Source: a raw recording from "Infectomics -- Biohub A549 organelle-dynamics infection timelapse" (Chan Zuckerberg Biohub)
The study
The archive films live A549 human lung adenocarcinoma cells carrying fluorescent organelle reporters, in 3D over time on the Mantis label-free and light-sheet microscope, either uninfected or given Zika or dengue virus, to follow cell and organelle dynamics during infection.

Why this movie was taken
It is one of four fields from well B2 (dengue virus, MOI 5); four fields from well B1 are the uninfected controls with the same layout, timing and contrast. Fields of one well may overlap, so they are not independent replicates. Top panel: fluorescence projection, green = H2B (nucleus), magenta = CAAX (plasma membrane). Bottom panel: label-free phase of the same field, a single plane. There are 125 frames, 10 min apart, from 3 h to 23.67 h after infection (taking the archive's hours post perturbation as the first frame); virus addition is not filmed. Scale 0.191 µm per pixel. The projection may not span the cells' whole depth; it is shown with gamma 0.7, and the brightest parts can saturate. Bleaching, drift and focus are not corrected. No channel reports which cells are infected. The field was not chosen for what it shows.

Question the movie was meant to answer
Do the nuclei, plasma membranes, shape and behaviour of cells in a dengue-exposed well change over this period, and if so how and when, compared with uninfected cells?

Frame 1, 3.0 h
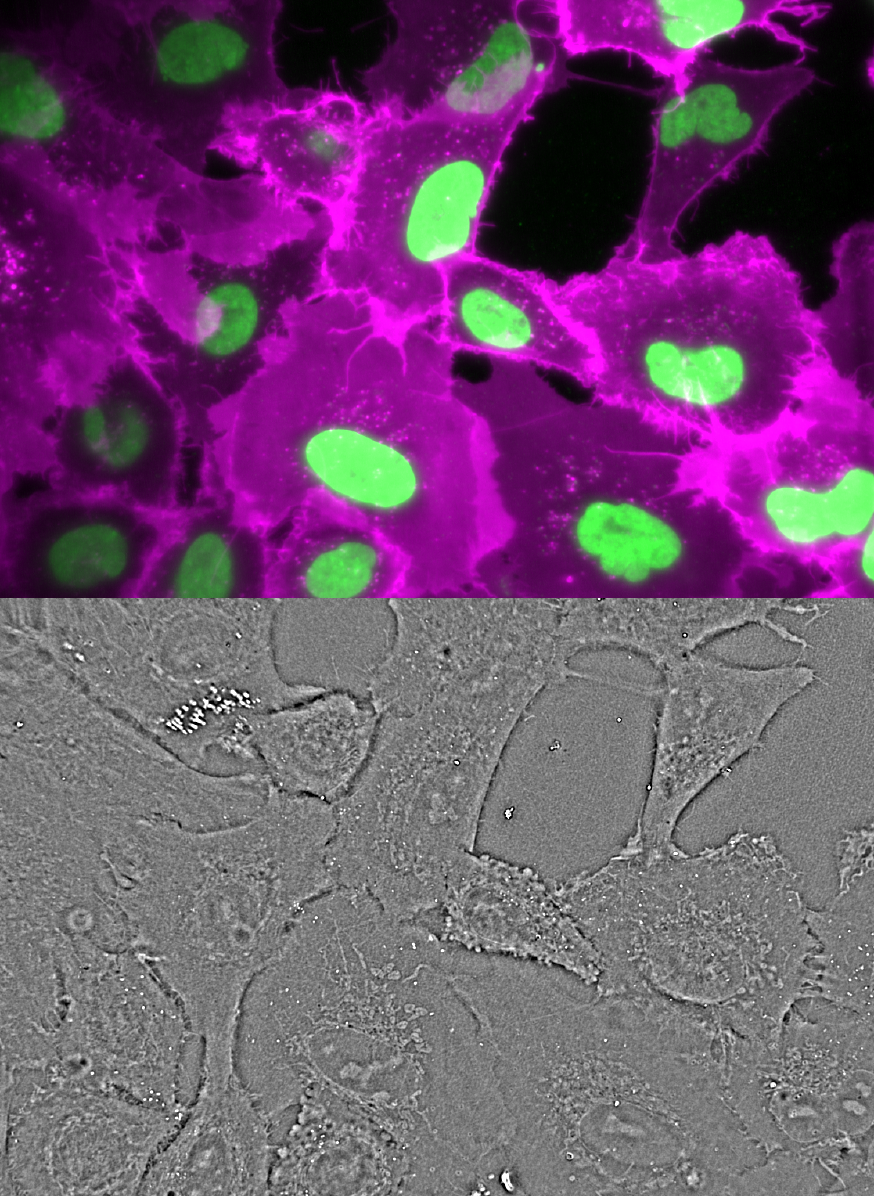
These A549 cells form a loose epithelial sheet, and most appear healthy and well attached. H2B packages their DNA, so it outlines the chromatin; the CAAX tag is a lipid anchor that holds its reporter on the inner face of the plasma membrane. That membrane brightens where it folds into ruffles and retraction fibres or where neighbours overlap, and the puncta near several nuclei are probably endosomes carrying internalised membrane. Actin normally pushes out broad lamellae while adhesions hold the cell flat, and here cells spread thinly over one another and border open gaps they could migrate into.

All the nuclei in view are in interphase, with smooth envelopes and, in phase, visible nucleoli. Several are lobed or indented, which is common in this aneuploid cancer line and is not evidence of infection. Differences in H2B brightness probably reflect mostly expression level. A small, narrow cell at the centre has a knobbly, granular edge in phase, so it may be retracting or stressed.

Dengue is known to enter by endocytosis, then translate and replicate its RNA on ER membranes over many hours. At 3 h little visible damage is expected, and nothing here identifies infected cells. The test is whether shape, adhesion, division or survival later departs from the controls.

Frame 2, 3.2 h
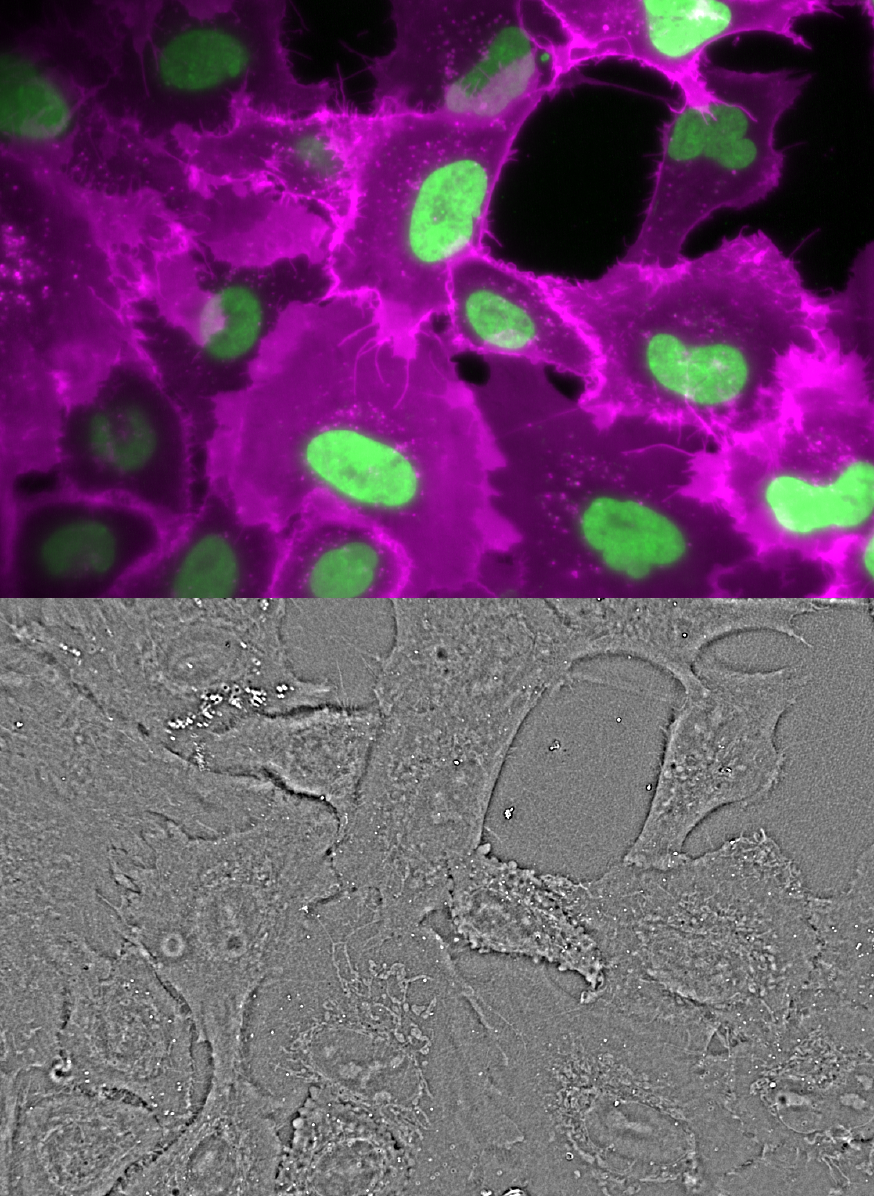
The cells are remodelling their edges over these ten minutes without dividing, rounding up or detaching. The cell beside the large gap gives the clearest case: its pointed outer corner draws in while a rounded lobe with fine spikes bulges from the same flank, and its foot widens against the neighbour below. Actin polymerisation probably drives the new lobe, while myosin contraction and adhesion release pull in the corner. Its nucleus now looks more deeply lobed, perhaps deformed by these forces or simply rotated.

The compact cell in the upper left stretches a tapered process along its neighbours, and the broad flat cell's smooth CAAX-rich margin becomes serrated, as if protrusion and retraction alternate along it. The small knobbly cell stays attached, so any stress there has not progressed.

Nuclei remain in interphase; slightly dimmer H2B in many of them more likely reflects bleaching or focus than chromatin loss. Uninfected A549 cells also move this way, so none of this indicates infection.

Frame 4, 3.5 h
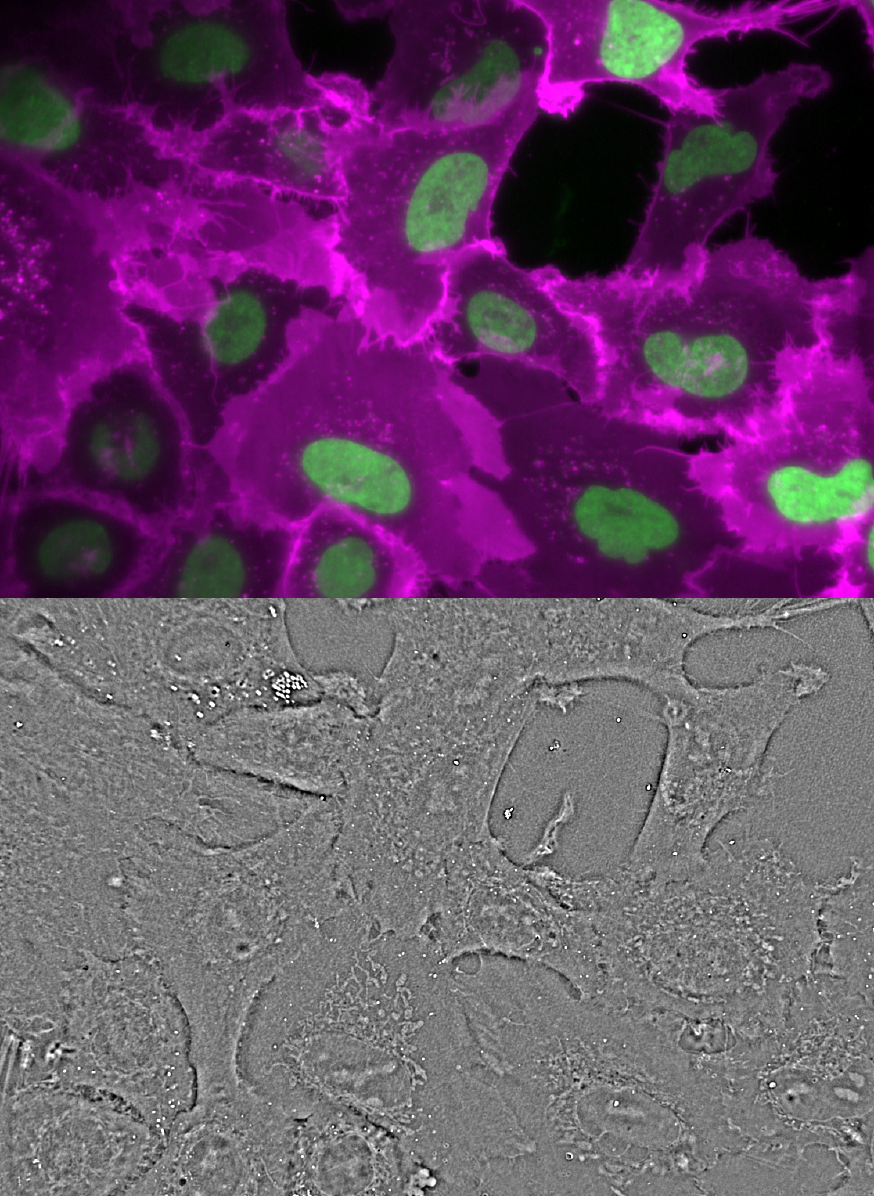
The cells are trading territory, with lamellae advancing and withdrawing over neighbours while the sheet stays attached. The broad flat cell now pushes two tongues across its neighbour. They stand out because CAAX-labelled membranes are stacked there, and a cleft remains between them, so actin probably drives the margin forward unevenly. The cell beside the large gap's inner edge loses the long fibres trailing from its foot by 3.5 h and spreads a ruffled lamella there instead, a switch from retraction to protrusion. At left, a neighbour's lamella slides off the nucleus it partly covered.

The cell on the far side of the gap extends a process with a ruffled tip, and its nucleus becomes less lobed, so that shape was at least partly reversible or a matter of orientation.

The small central cell's knobbly edge smooths as the openings beneath it narrow, which weakens my earlier suggestion of stress, though phase focus may contribute. H2B dims broadly without condensation, consistent with bleaching. Nothing here points to infection.

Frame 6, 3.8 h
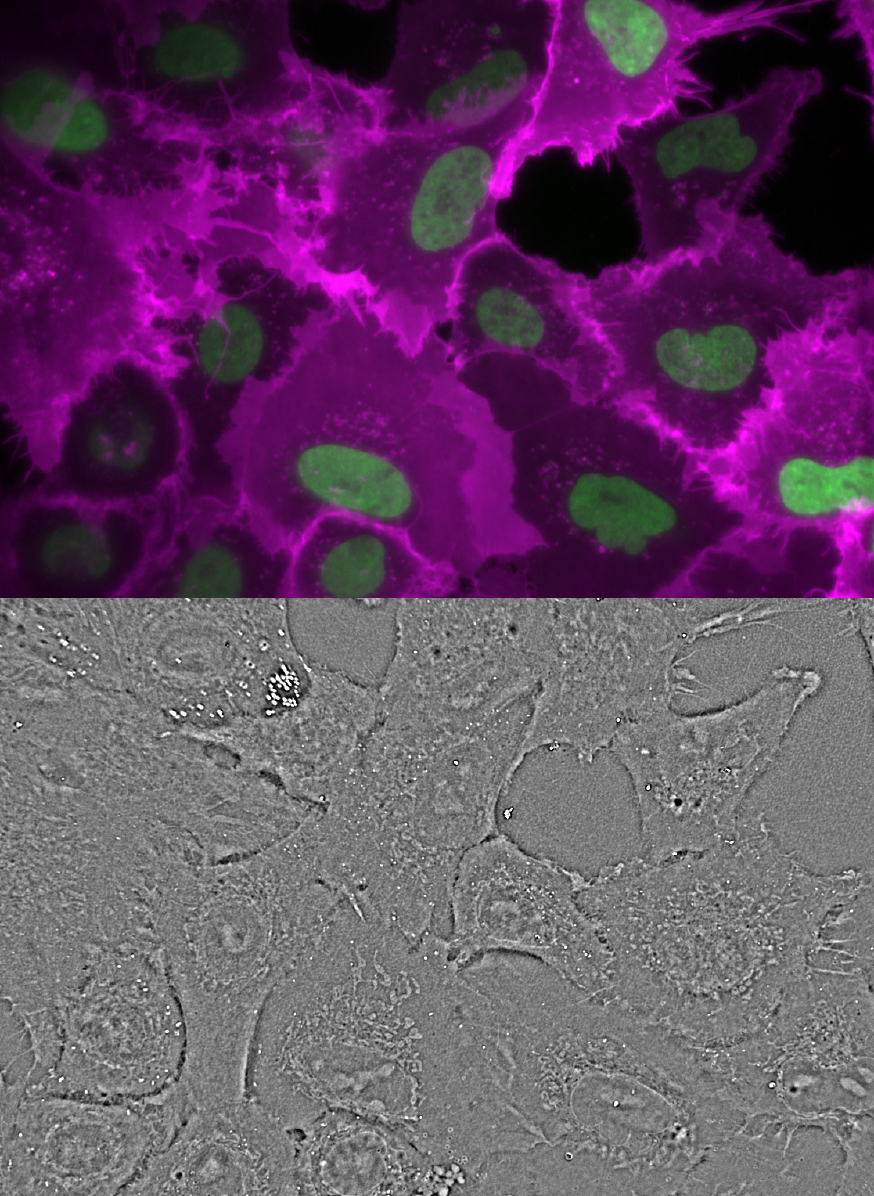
The cell above the large gap throws a lamella into it. Between 3.5 and 3.7 h a dense, CAAX-bright ruffle sweeps across the upper part of the opening, whose area falls by about two fifths, from roughly 670 to 395 µm². By 3.8 h the gap has hardly narrowed further, but the ruffle has flattened into a broader, spiked lamella. Branched actin probably drives the fast advance, and new adhesions would then let the folded membrane settle onto the substrate. This is a different cell from the one at the gap's inner edge that re-spread its foot earlier, so protrusion into open space is not confined to one cell.

The broad flat cell fills the cleft between its two tongues by 3.7 h, so it now overlaps its neighbour along one continuous front. Lamellae on the right meet and cover a smaller opening, while a rounded ruffle on another cell's margin appears at 3.7 h and is gone by 3.8 h. At left, a lamella again overlies the neighbour's nucleus, then leaves thin, branching strands, probably retraction fibres.

Nuclei stay in interphase without condensation. Spreading like this argues against early loss of adhesion but says nothing about which cells are infected.

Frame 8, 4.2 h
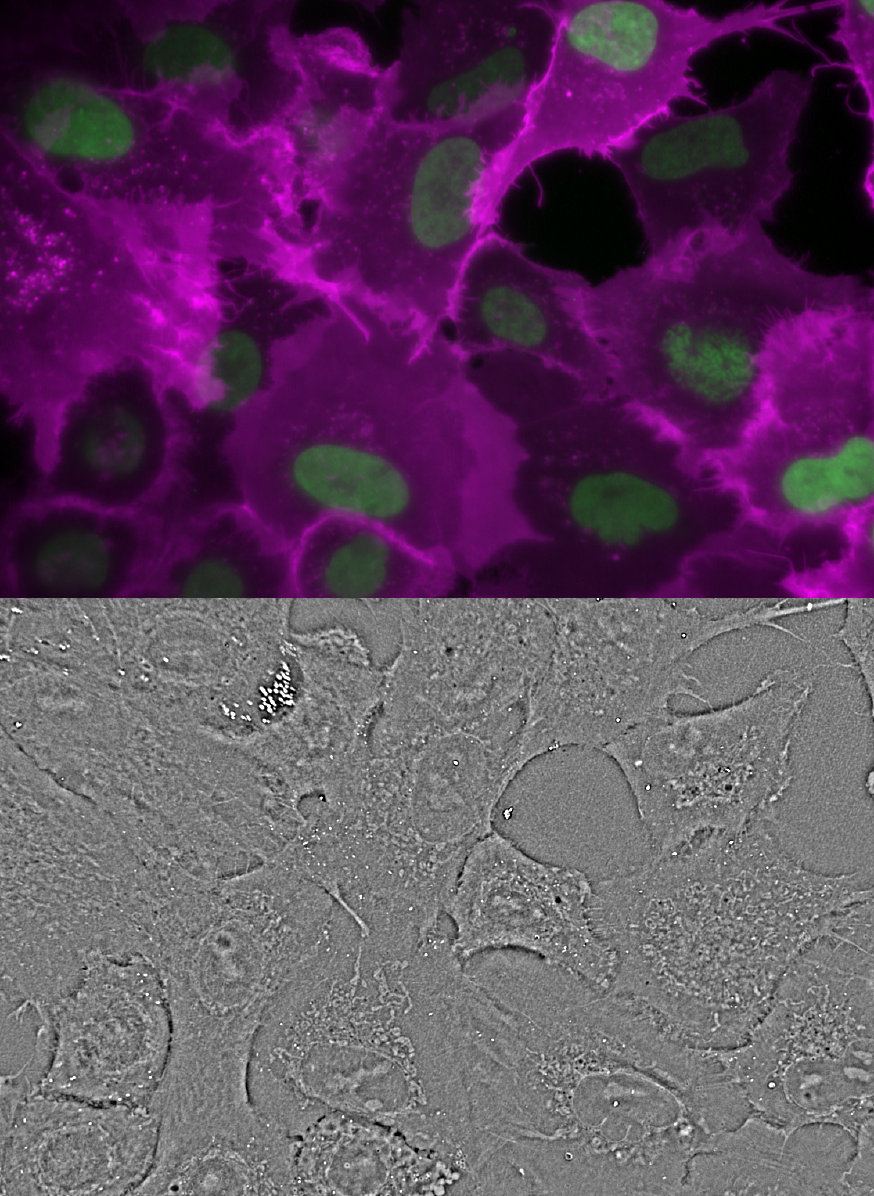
One cell, the broad one right of the small central cell, is entering mitosis, the first sign of division in this field. Its H2B changes from a smooth, indented nucleus at 3.8 h to grainier chromatin at 4.0 h and coarse, ragged clumps by 4.2 h, while its nuclear outline fades in phase. Condensin and mitotic kinases probably drive this compaction, and the loss of outline suggests late prophase or early prometaphase. Apoptotic condensation is less likely, because the nucleus neither shrinks nor fragments. The cell has not rounded up, though its spiky margin is smoother.

The cell above the large gap stops advancing but keeps its ground: the gap stays near 380–400 µm², while the spiked front tightens into a smooth, concave arc trailing a fibre, probably a margin under actomyosin tension between its adhesions. Its foot meanwhile spreads over the neighbour's nucleus. At left, a dense lamella advances again over the neighbour's nucleus.

Entry into mitosis shows this cell is still cycling, but does not reveal whether it is infected.

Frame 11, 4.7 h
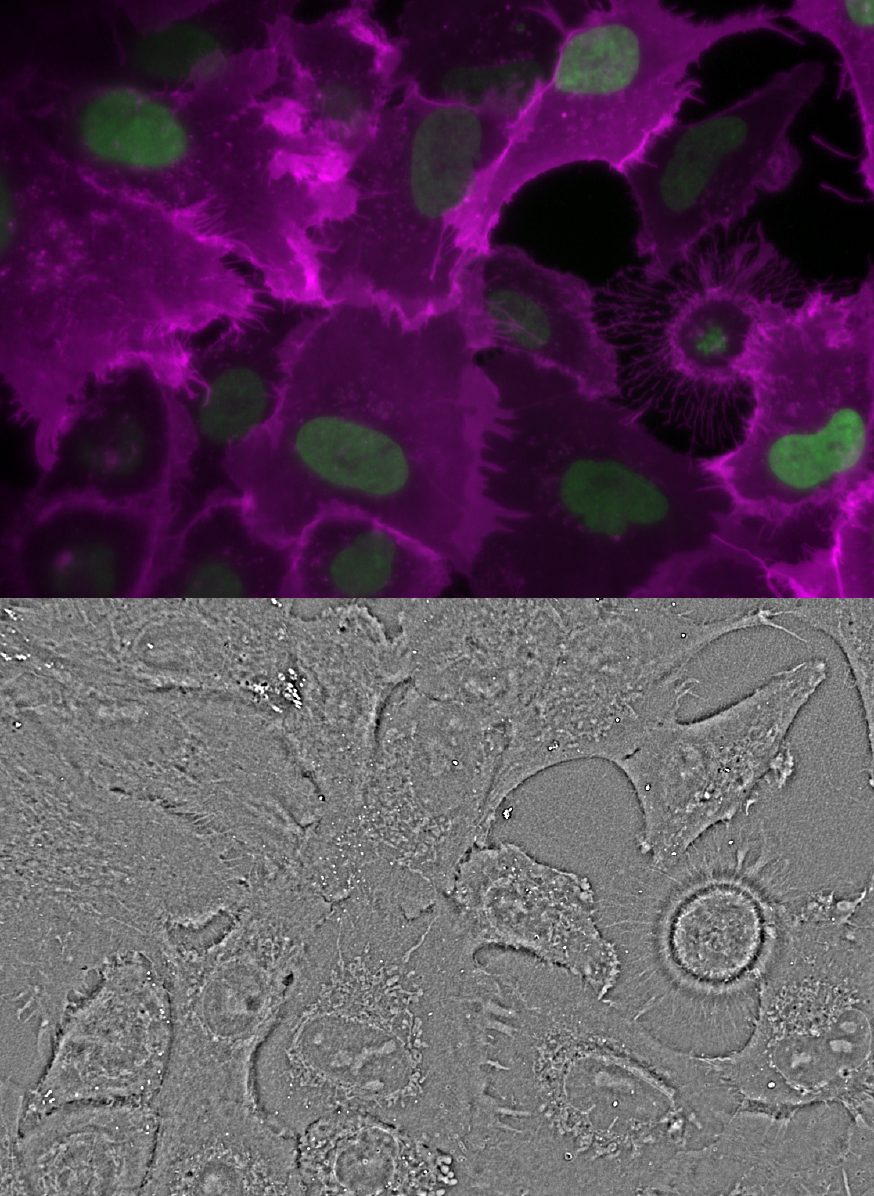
The dividing cell has rounded up, confirming the mitotic entry suggested at 4.2 h. Most of the change takes no more than ten minutes: by 4.3 h the flat cell has pulled into a thick body with one corner still drawn out, and by 4.7 h it is a smaller, smooth sphere. Focal adhesion disassembly, RhoA-driven cortical myosin and osmotic pressure are known to drive such rounding. CAAX-rich retraction fibres radiate toward its former margin, still tethering it and, in other cells, helping orient the spindle. Its chromatin gathers into a compact, irregular cluster, probably prometaphase; no clear metaphase plate or separation appears, and a projection missing part of the taller cell could make the cluster look small.

The broad flat cell's smooth front draws back by 4.5 h into finger-like strands, reversing its advance. At left, the lamella clears its neighbour's nucleus, leaving a spiky edge. None of this distinguishes infection.

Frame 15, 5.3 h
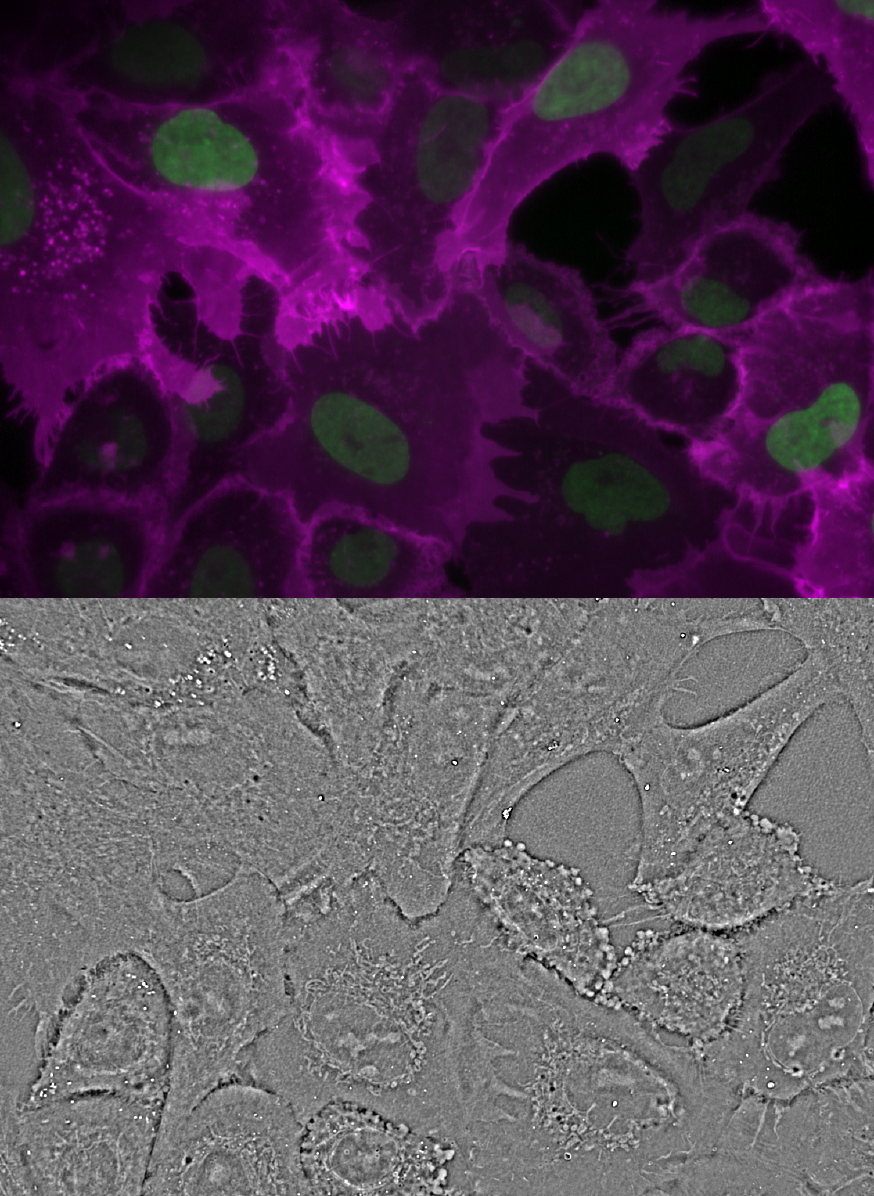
The rounded cell has divided its chromatin and pinched in two, and its two daughters are re-entering interphase. Between 4.7 and 4.8 h it pinches into two bulging halves, so anaphase fell between frames. An actomyosin ring probably drives the constriction, while blebs around both halves suggest cortical pressure being released. Two chromatin masses are clear by 5.0 h; by 5.3 h each daughter has flattened and carries a broader, smoother nucleus, consistent with decondensation and envelope reassembly. A CAAX-bright border separates them, but whether the bridge between them has been cut is not visible. About 50 minutes from visible condensation to cleavage argues against mitotic arrest, without revealing infection.

The small central cell's edge beads again as the daughters spread beside it, so its earlier smoothing was only temporary; blebbing or stress remains possible.

At upper left, the cell with the bright nucleus shifts that nucleus inward by more than half its length. Below, a lamella retracts by 5.0 h, exposing a gap, then sends tongues back across it and over the neighbour's nucleus.

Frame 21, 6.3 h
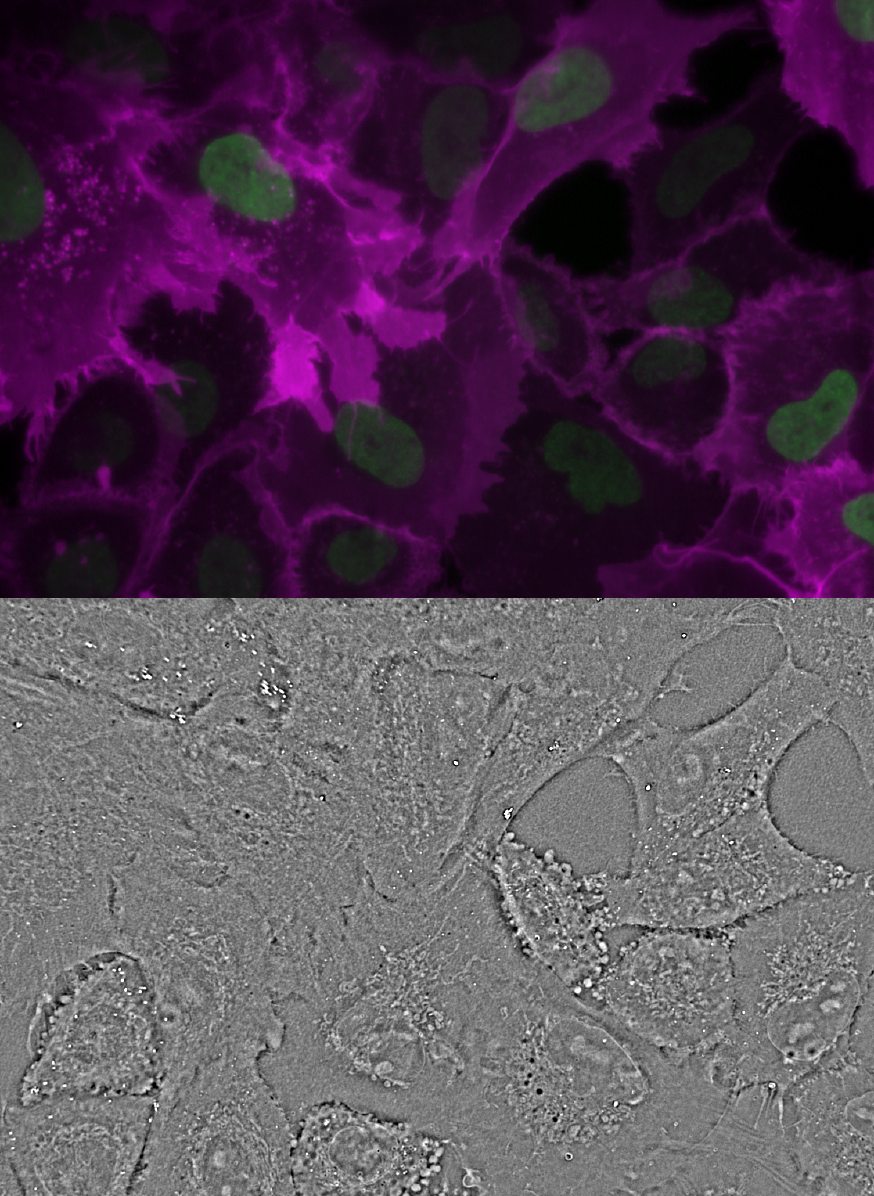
The cell with the bright nucleus, at upper left, is redirecting its spreading toward the broad flat cell. Its spiky margin fans out by 5.5 h and splits into fingers by 5.7 h, and one finger reaches over the neighbour's nucleus by 6.0 h. That finger then pulls back into a dense, CAAX-bright patch by 6.3 h, probably because adhesion on top of another cell is weak and myosin contraction folds the membrane. A second finger beside it lengthens meanwhile to the edge of the same nucleus, so the front exchanges one arm for another rather than retreating. Its nucleus turns and shifts in the same direction by roughly half its length, so the cell body may be following. Behind, the tongues seen at 5.3 h withdraw, leaving one broad bay; thin, CAAX-labelled membrane now covers its former bare gaps.

The daughters keep spreading: the upper one has largely lost its beaded border, and its nucleus is broader, supporting successful mitotic exit. The small central cell stays beaded but attached, so persistent blebbing or stress is possible. No further mitosis or death appears, and infection status remains unknown.

